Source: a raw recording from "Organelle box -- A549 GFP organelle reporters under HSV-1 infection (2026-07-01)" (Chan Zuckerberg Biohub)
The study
Live A549 human lung adenocarcinoma cells, each well carrying one GFP-tagged organelle marker, were left uninfected or given mCherry-tagged herpes simplex virus 1 (HSV-1) at MOI 3 and imaged on a spinning-disk confocal every 3 h.

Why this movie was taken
It is one of 16 fields of infected well B1 with GFP-tagged NPM1; 9 fields of well A1 are the uninfected control. The collection records organelle markers with and without virus; nobody chose this field for what it shows. Top left: NPM1-GFP (nucleolus marker), maximum projection that may not span the cells' whole depth. Top right: label-free phase reconstructed from brightfield, one plane. Bottom left: viral mCherry, which fills infected cells, one plane. Bottom right: Hoechst (DNA), one plane. Seven frames at 0, 3, 6, 9, 12, 15 and 18 h after virus was added; 0.351 µm per pixel. Contrast is fixed, with gamma 0.7 for fluorescence; the brightest parts can saturate. There is no correction for bleaching, drift or focus. Cells can move, divide or detach unseen between frames. Fields of one well may overlap and are not independent replicates.

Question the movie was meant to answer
No specific question is stated; one can ask whether, when and in which cells NPM1-GFP, DNA staining, cell shape or mCherry signal change over 18 h after virus addition.

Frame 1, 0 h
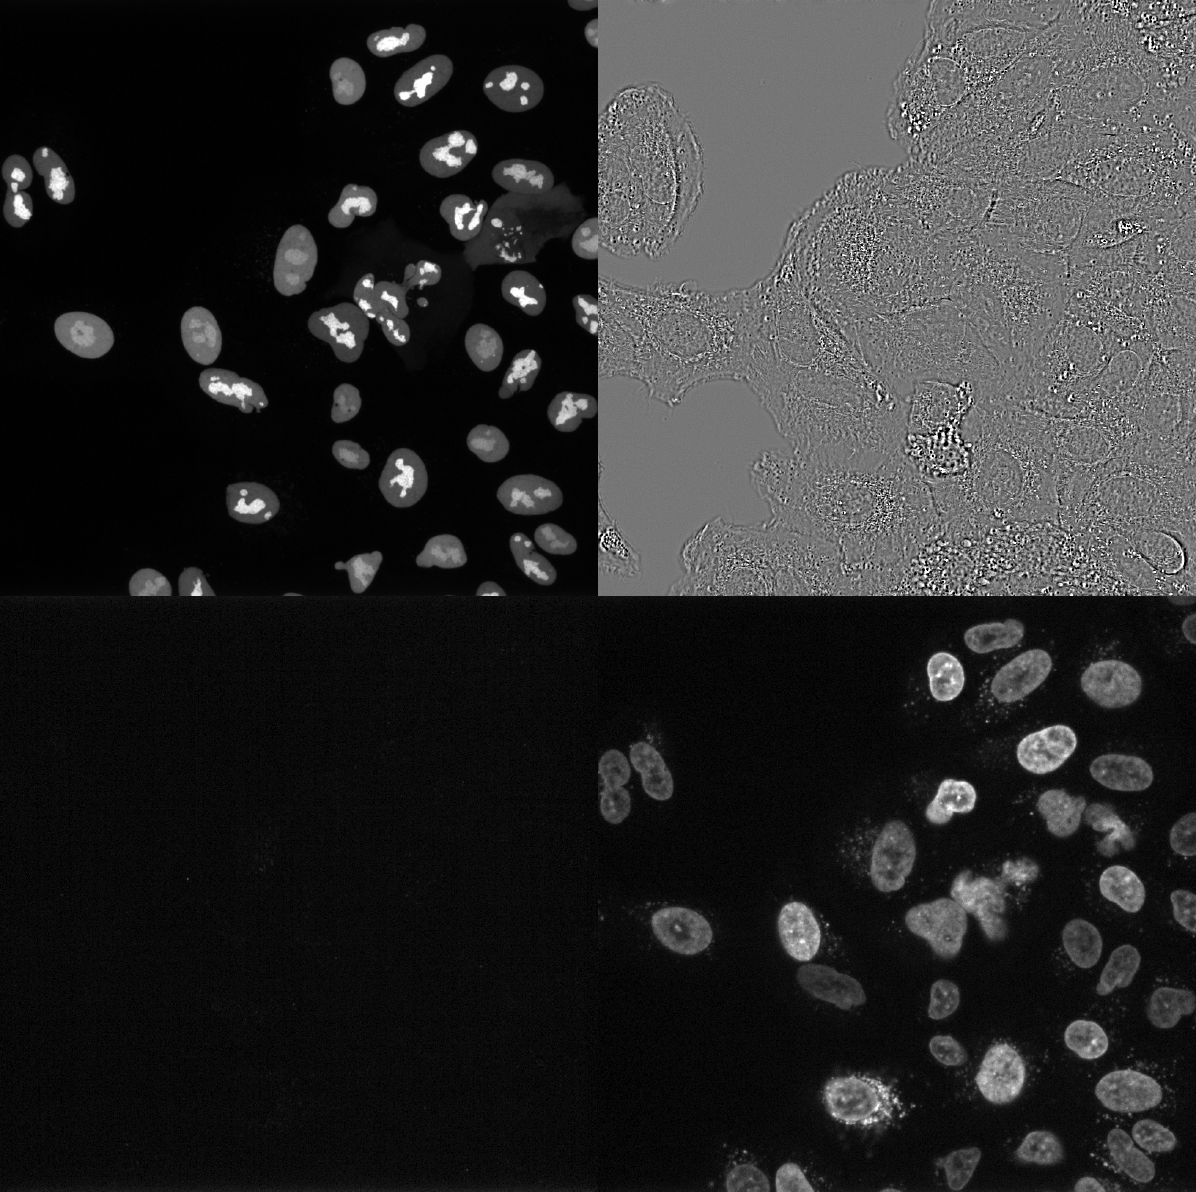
A549 cells form a flat epithelial sheet with an open edge, plus a few separate cells, and their nucleoli are at work before the virus has had time to act. NPM1 is known to concentrate in the nucleolus's outer granular component, where ribosomal subunits are assembled, and it shuttles through the nucleoplasm and cytoplasm. Here NPM1-GFP marks compact, often lobed nucleoli against a weaker nucleoplasmic pool, as expected of active ribosome production. Cells differ widely in total GFP, probably because of expression level, so each is best compared with itself.

HSV-1 is known to replicate its DNA in the nucleus, building compartments that displace chromatin and disturb nucleoli. The experiment can show whether NPM1 disperses as viral mCherry appears. No cell has detectable mCherry yet, which fits the time needed for entry and expression but does not show which cells carry virus.

Some cells are already abnormal. Two neighbouring cells in the sheet have irregular or multilobed DNA, fragmented NPM1 foci and faint cytoplasmic NPM1-GFP, perhaps after faulty division or nuclear envelope damage. One compact, granular cell may be dying. Several cells also hold Hoechst-positive puncta around the nucleus, possibly dye in lysosomes. These features predate detectable infection and shouldn't later be credited to it.

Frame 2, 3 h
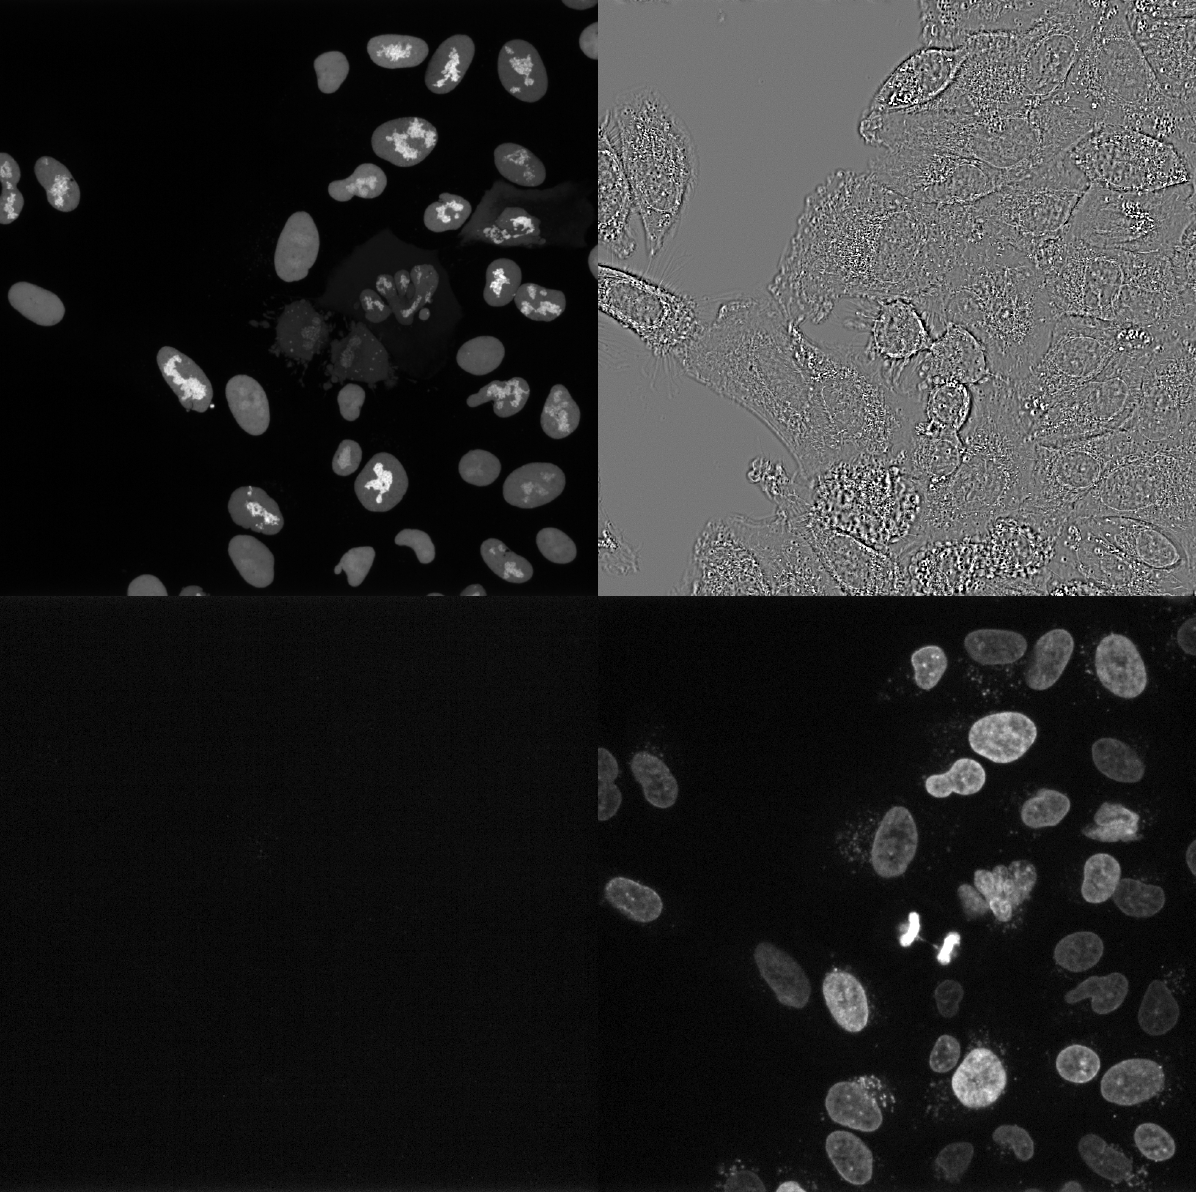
NPM1 is leaving the nucleolus in many cells before any mCherry is detectable. In several dimmer cells, nucleoli visible at 0 h have nearly melted into an even nucleoplasmic pool; many brighter cells keep NPM1-rich nucleoli that have become ragged and granular, while a few stay compact. The typical nucleolar-to-nucleoplasmic NPM1 contrast falls from about 4.7 to 2.8. Most nuclei stay oval with little change in Hoechst staining, so this looks like nucleolar reorganisation rather than nuclear collapse. Two uninfected fields imaged the same way keep compact nucleoli with unchanged contrast, so dye or light alone is an unlikely cause. Exposure to virus is the likelier one, perhaps through viral proteins made before the reporter is detectable, but the movie doesn't show which.

A few cells, including the separate ones, have also begun to contract and leave retraction fibres.

One cell, probably the lobed-nucleus neighbour of the multilobed cell, is dividing. Its condensed chromosomes have separated into two sets still joined by a thin DNA bridge, suggesting faulty segregation. NPM1 fills both rounded halves, as expected once mitosis dismantles nucleoli, so this dispersal is separate. The multilobed cell and its neighbour keep cytoplasmic NPM1-GFP.

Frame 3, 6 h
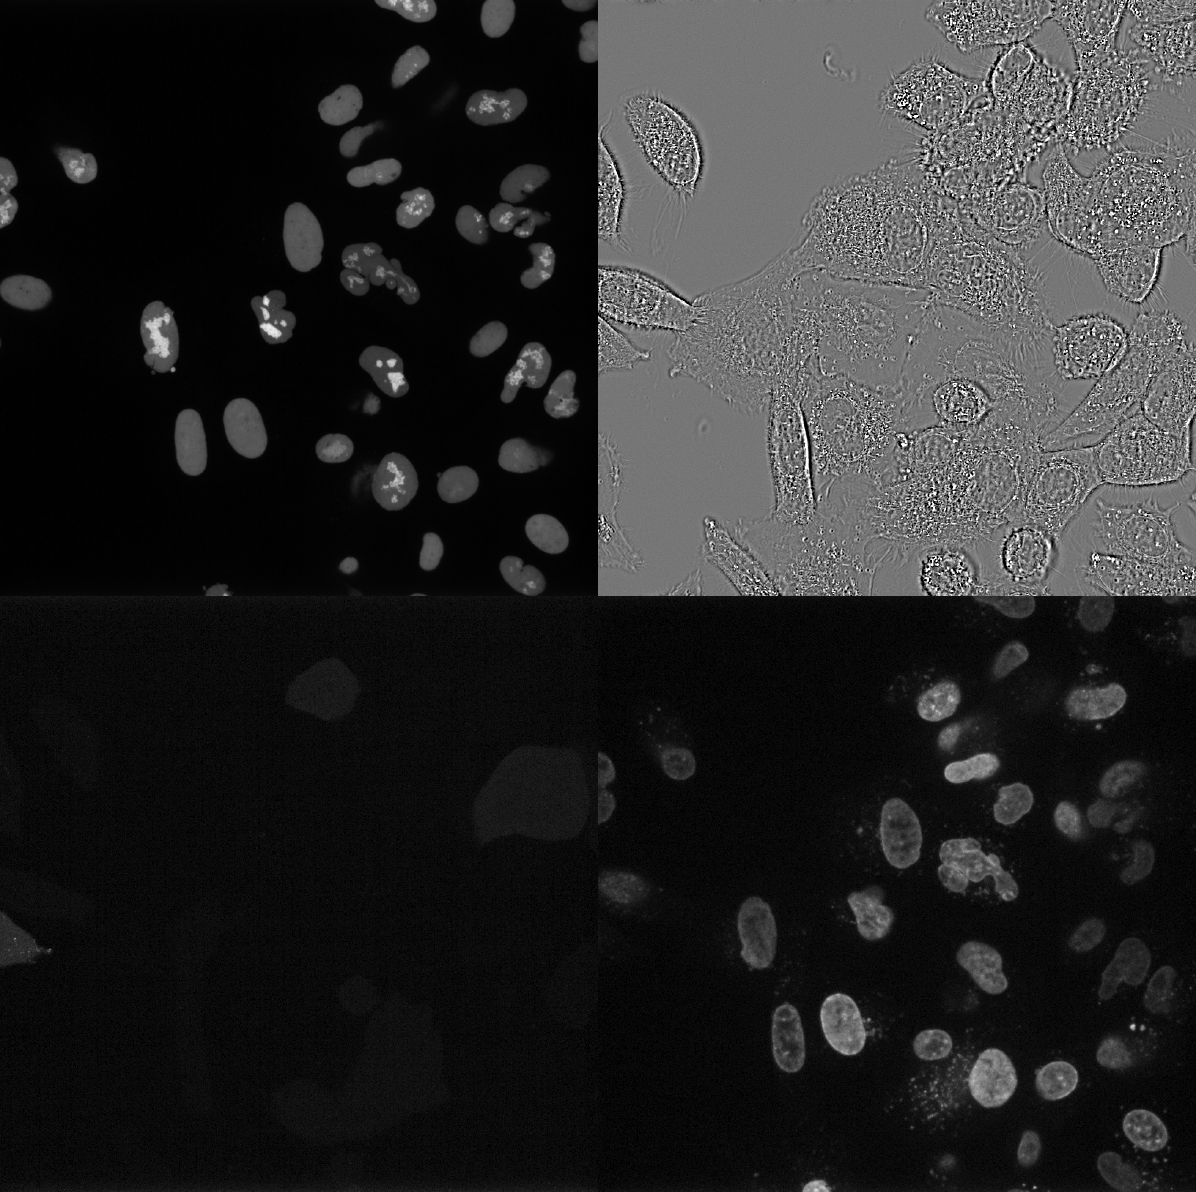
Viral gene expression has become detectable: mCherry now fills roughly ten cells, mostly very faintly, and is brightest in one at the left edge. NPM1 continues to disperse, though not in step with the reporter. Several mCherry-dim nuclei are nearly uniform, while a large, weakly positive cell near the right side of the sheet appears to contain a nucleus that keeps NPM1 foci. The large nucleus low in the sheet has gone from a compact nucleolus to ragged strands. Uninfected cells keep compact nucleoli at this time, so this fits early viral disruption running ahead of the reporter.

The dividing cell has probably produced the two lobed nuclei now beside its former position. Their dense, smooth-edged nucleoli show that these daughters can still reassemble nucleoli; the lobing fits faulty segregation. The multilobed cell has lost its cytoplasmic NPM1-GFP by re-import, degradation or, perhaps, late completion of an earlier division; a cell in an uninfected field makes the same change.

Gaps have opened in the sheet, and several cells are rounder with retraction fibres, suggesting weakened adhesion. Uninfected sheets spread and close their gaps over the same hours, so the contraction goes with infection.

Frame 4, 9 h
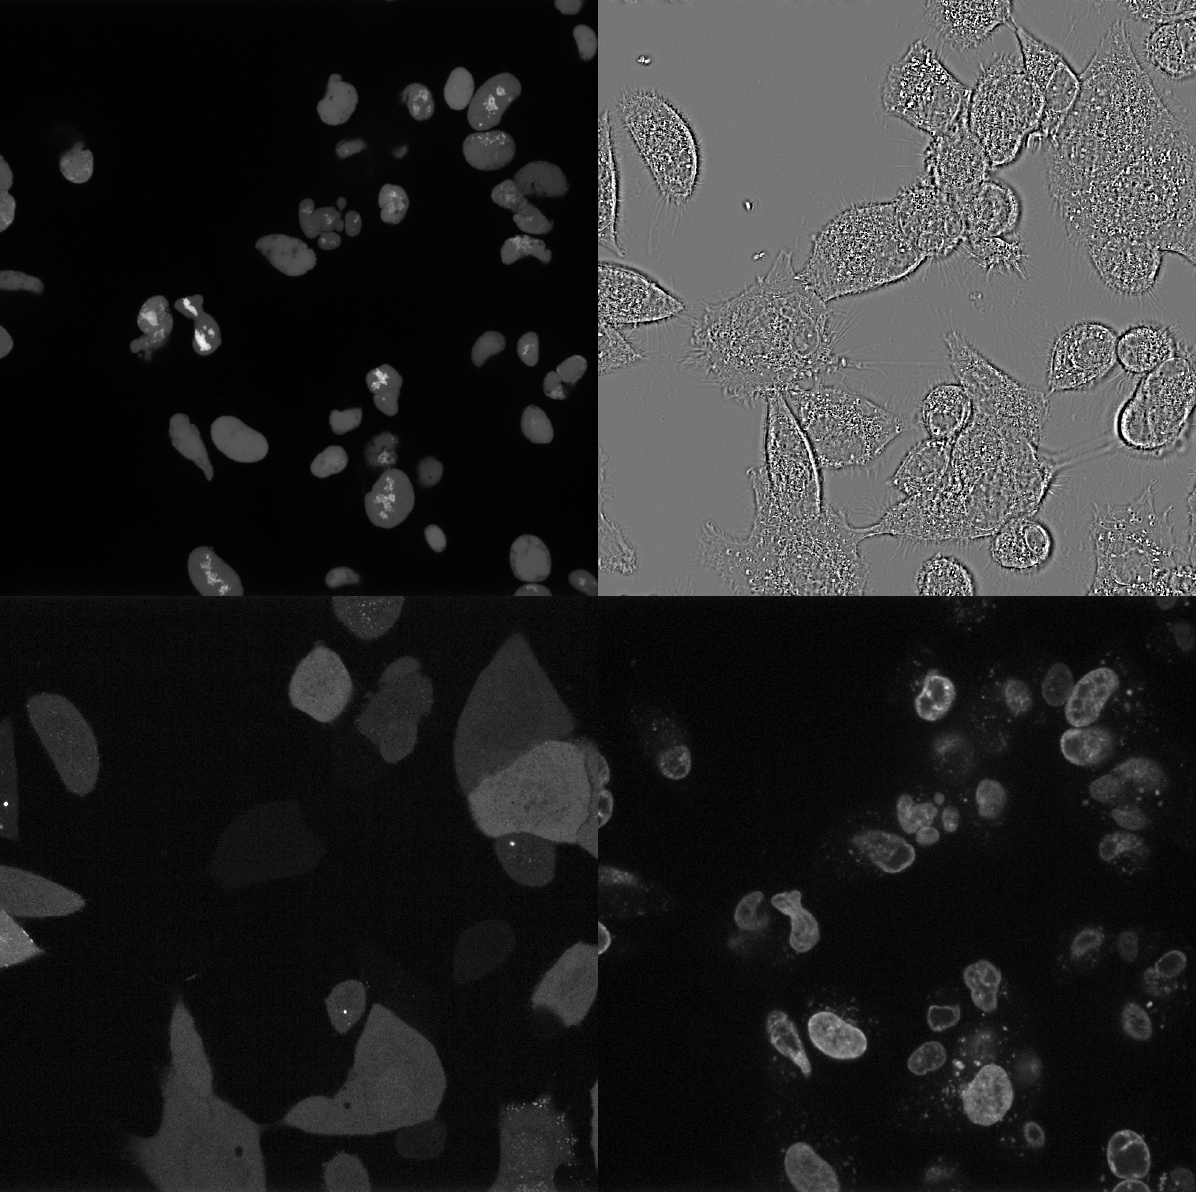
Infection has moved into strong reporter expression, and some nuclei now show the remodelling expected of viral DNA replication. mCherry fills many more cells and has risen sharply in those already positive. In the compact positive cell at the upper edge of the sheet, NPM1-GFP was already dispersed; Hoechst now forms a rim around a darker interior, probably because growing replication compartments push chromatin outward. A few other nuclei show similar rims.

NPM1 loss still doesn't track mCherry. The large positive cell low in the sheet keeps its ragged NPM1 strands and even Hoechst, while a mCherry-dark neighbour has uniform NPM1. Two neighbouring nuclei in a mCherry-dark area keep dense nucleoli, although both are distorted.

The sheet has split into islands and rounded cells, with long retraction fibres; this contraction may be bending nuclei. The multilobed nucleus has probably become a cluster of separate-looking bodies. Sharp mCherry steps between touching cells argue against their fusion.

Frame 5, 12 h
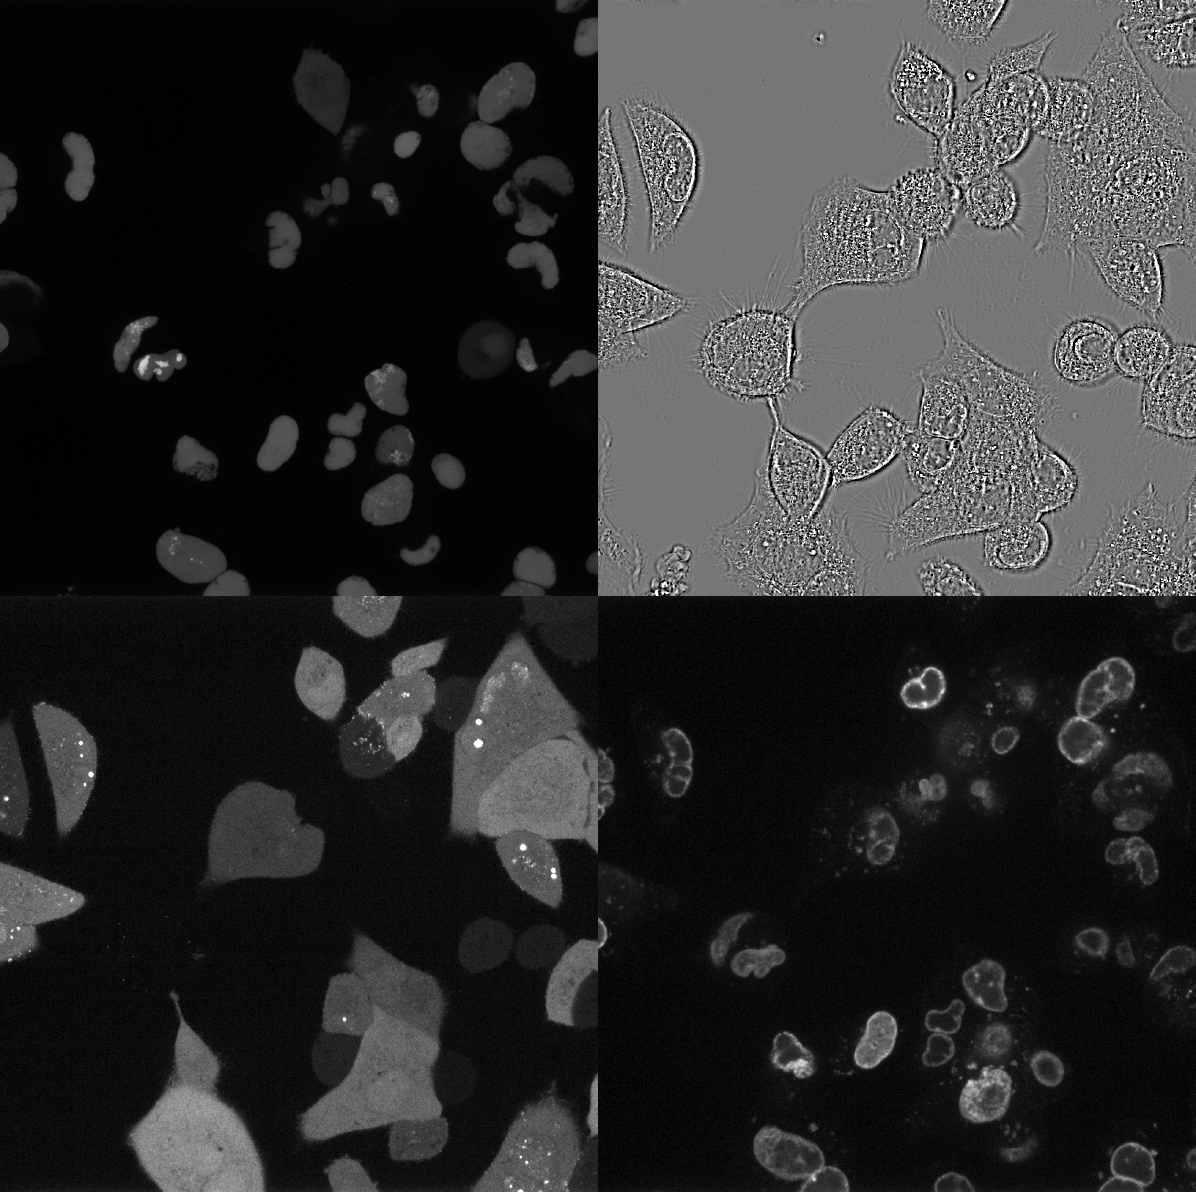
Viral gene expression and nuclear remodelling are now spreading together. mCherry has risen in most positive cells and appeared in others, and Hoechst forms rims around dark interiors in many nuclei, as expected when replication compartments push chromatin outward. The two large positive cells low in the field have lost most of their ragged NPM1 strands, leaving nearly even nucleoplasmic NPM1, so their nucleoli probably persisted longer rather than resisting.

NPM1-GFP now also spreads through the cytoplasm of about three cells, including the compact positive cell at the upper edge and a weakly positive round cell near the right side, although both keep Hoechst rims. A leaky nuclear envelope or altered transport could explain this.

Two nuclei now lie within one rounded, mCherry-dark outline, but they are probably not sisters. The one with dense nucleoli appears to be a daughter of the earlier division; the other, whose nucleolus has largely dispersed, matches an elongated nucleus that was already separate when that cell divided. Fusion or close overlap is likelier than failed cytokinesis. The other daughter, in the lower island, has become clearly mCherry-positive and lost most of its dense nucleolus in this same interval, so sisters differ in timing.

A nearby mCherry-dark cell still has uniform NPM1. Bright mCherry puncta have multiplied in several cells, perhaps in vesicles or aggregates.

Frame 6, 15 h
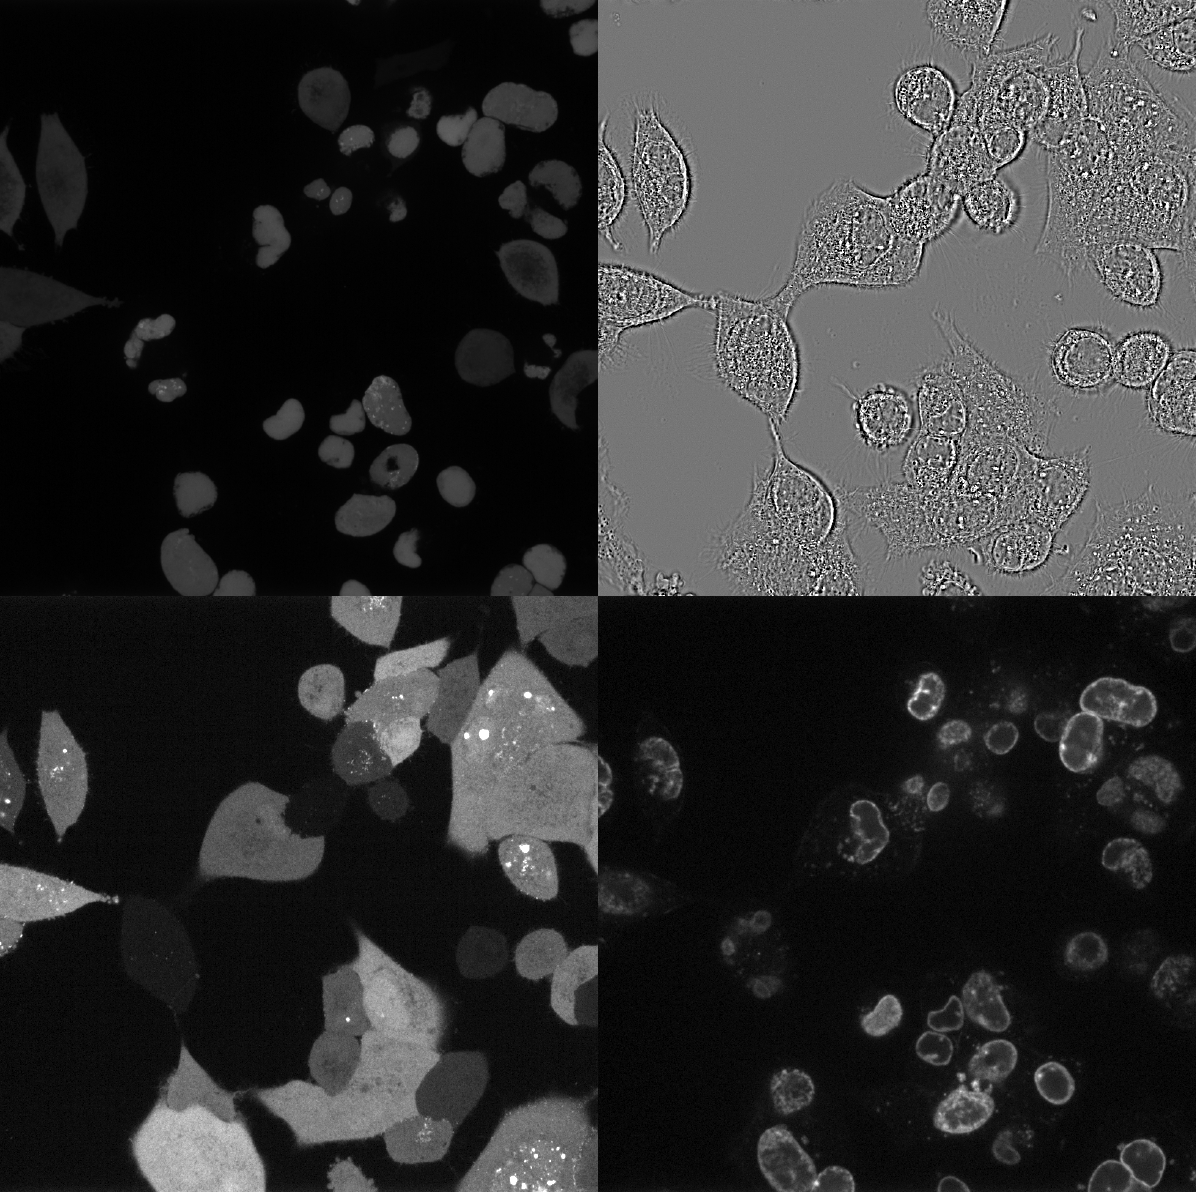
Infection has reached nearly every cell, and NPM1-GFP is leaving the nucleus in more of them. The cell with two nuclei now shows faint mCherry, and the dense nucleoli of its daughter nucleus have mostly dispersed, leaving lobed nuclei with weak foci. In that nucleus NPM1 loss and viral expression appear within the same interval, as they did three hours earlier in its probable sister, which fits a viral cause. Its companion nucleus had largely dispersed NPM1 before mCherry was detectable. The multilobed cell is also faintly mCherry-positive.

NPM1 now fills the cytoplasm of at least eight cells, up from about three, including the spindle-shaped cell near the left edge, its positive neighbours and the oval cell near the right side. In the spindle-shaped cell and part of the oval cell's nucleus, crisp Hoechst rims have become patchy, so their nuclear envelopes may be leaking. The weakly positive round cell keeps a fairly regular rim although its NPM1 is now nearly even from nucleus to cytoplasm, so altered transport remains possible. The very bright cell low in the sheet still keeps NPM1 nuclear, so reporter level alone doesn't predict this step.

The mCherry-dark cell with uniform NPM1 has rounded, and its nucleus covers about a third less area. Delayed expression or stress could explain this.

